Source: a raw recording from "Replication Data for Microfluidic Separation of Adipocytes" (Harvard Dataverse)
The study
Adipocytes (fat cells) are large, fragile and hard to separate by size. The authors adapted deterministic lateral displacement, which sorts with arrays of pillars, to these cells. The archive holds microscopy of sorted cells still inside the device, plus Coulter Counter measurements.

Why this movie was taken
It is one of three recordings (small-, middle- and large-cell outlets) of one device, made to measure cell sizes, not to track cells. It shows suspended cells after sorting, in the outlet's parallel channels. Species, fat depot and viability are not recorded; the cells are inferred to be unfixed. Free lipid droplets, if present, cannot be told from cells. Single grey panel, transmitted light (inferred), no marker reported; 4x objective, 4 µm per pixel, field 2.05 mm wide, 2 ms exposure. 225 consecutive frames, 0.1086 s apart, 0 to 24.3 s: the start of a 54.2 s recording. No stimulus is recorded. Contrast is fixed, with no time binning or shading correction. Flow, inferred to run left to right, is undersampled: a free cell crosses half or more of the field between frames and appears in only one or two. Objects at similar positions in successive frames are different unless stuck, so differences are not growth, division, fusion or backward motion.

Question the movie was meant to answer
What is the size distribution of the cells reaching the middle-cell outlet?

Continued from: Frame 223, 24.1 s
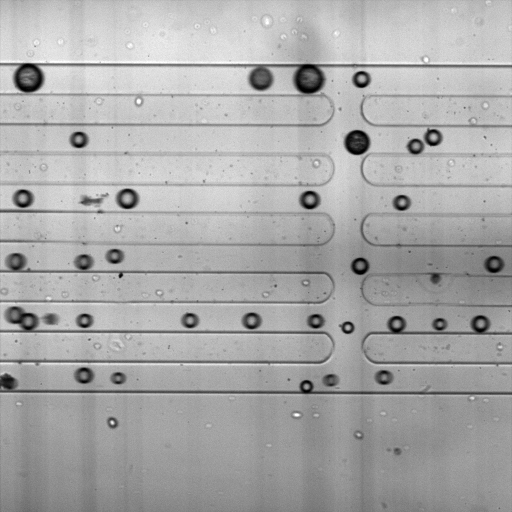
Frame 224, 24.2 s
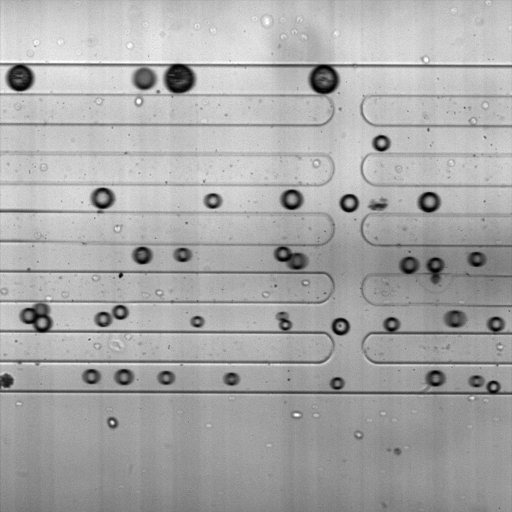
The outlet keeps delivering large fat cells in a run, while cells within each channel move at their own pace. In the top channel, the dark body of about 115 µm reaches the gap at about 11 mm/s, its interior still dark but more mottled, again favouring many droplets or a coating. The grey-and-dark pair behind it must be new, because the earlier pair would have left the view. Such repeated pairing modestly favours a cause tied to large cells: a recurring cell state, or a channel-filling body pushing its neighbour out of focus toward the floor or ceiling.

Matched by height and spacing, three cells in the fourth channel moved at about 13 to 14 mm/s, faster than most there, probably because they rode near mid-depth. In the lowest channel, two mid-stream cells made about 13 mm/s, while one of about 55 µm at the outer wall made only about 7, so wall cells are overcounted.

The 50 µm body between the wall ends was replaced by one of about 70 µm, so it had not lodged. Delivery rises to about 37 bodies.

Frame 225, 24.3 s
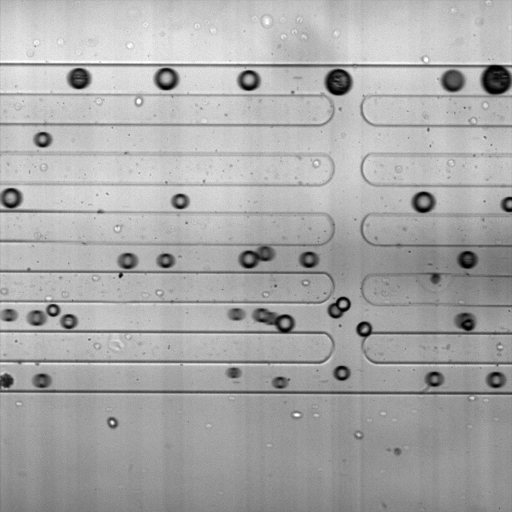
The outlet keeps passing its large-cell group without lodging, and delivery holds at about 36 fat cells. In the top channel, the dark bodies of about 105 and 115 µm reappear downstream at about 11.7 mm/s, still dark, one of them grainy at the gap. The grey body between them makes about 11.4 mm/s, so it falls back slightly from the dark one ahead. They are therefore neighbours rather than an adherent pair. The lag says little about depth, because other matched grey bodies have kept pace with their neighbours or outrun them.

Behind them come a streaked body and a clear-centred one, both about 85 to 95 µm, so similarly sized bodies again differ inside. Matched by its dark interior, a fourth-channel cell made about 12 mm/s, close to the third channel's pace, as expected if the channels share similar flow.

At the fifth channel's gap, a touching pair reaches one wall line and another cell meets a wall tip; whether any switches channel or catches remains untested.

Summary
The middle outlet carries suspended fat cells that pillars upstream have sorted by size. Stored triglyceride probably sets most cells' diameters and gives them their dark rims and bright centres. From 0.0 to 24.3 s the flow kept replacing the cells, so changes between views reflect delivery, not growth or fusion. Each view held 15 to 43 bodies, about 27 on average; these swings are close to what independent arrivals would give, over a slow rise from about 24 to 31. The largest bodies, about 100 to 125 µm, came mainly through the top channel and did cluster more than chance (2.7, 15.2, 21.9 and 24.3 s). Smaller ones favoured the lowest channels, probably through residual lateral sorting, and this gradient was unchanged across the gap, so few cells switch channels. Most matched mid-channel cells moved at roughly 10 to 13 mm/s in all six channels, a few objects at about 15 to 16 mm/s, and some at the walls at only 2 to 8 mm/s. Ragged material, probably incompletely dispersed tissue, passed intermittently. Even channel-filling bodies were not seen to lodge; one clump in the lowest channel stayed stuck throughout.

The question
The movie largely answers this. The median body is about 65 to 70 µm across, depending on where the blurred rim is cut, and roughly three quarters lie between 55 and 80 µm. The middle 90% span roughly 45 to 90 µm, with tails down to 20 to 35 µm (3.0, 17.1 and 22.6 s) and up to about 125 µm (15.2 s). Sized the same way, the small-cell outlet has a median near 45 µm and the large-cell outlet near 75 to 80 µm, so the middle outlet is intermediate but overlaps both. A fair distribution must pool all channels, count each cell once and sample long enough, because wall cells recur and large cells arrive clustered. Overlap and defocus blur edges, and motion smear makes width across the flow the safer measure. Free lipid droplets are a known source of bias in sizing such suspensions [PMC6224185] and cannot be excluded.

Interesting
First, some bodies have dark, streaked interiors that look grainier at the gap (20.8 and 24.3 s). They occur from about 60 µm upward but are much commoner among the largest: about three quarters of top-channel bodies over 110 µm, against a tenth of those of 70 to 85 µm. They could be adipocytes with many droplets, or cells coated in debris. I am fairly confident the texture is real, because it persists downstream, but unsure of its cause. Lipid, membrane and nuclear dyes on stationary cells at higher magnification would test this.

Second, evenly dim bodies recur (2.7, 15.2, 17.8 and 24.3 s). In the top channel about two thirds of sightings lie within 0.5 mm of a large body, against about a sixth for clear-centred cells. They may be damaged cells, a distinct cell state, or cells pushed out of focus by a channel-filling neighbour; their speeds show no consistent lag. The association is fairly secure, its cause unknown. Focal series with a viability dye would separate these.

Third, bodies of 20 to 35 µm reach an outlet meant for middle sizes, at only a few per cent of sightings and overcounted when slow. They could be small adipocytes, or lipid released from broken cells, which would point to damage during preparation or sorting. Their presence is clear, their identity unknown. Nuclear and lipid staining before and after sorting would decide.

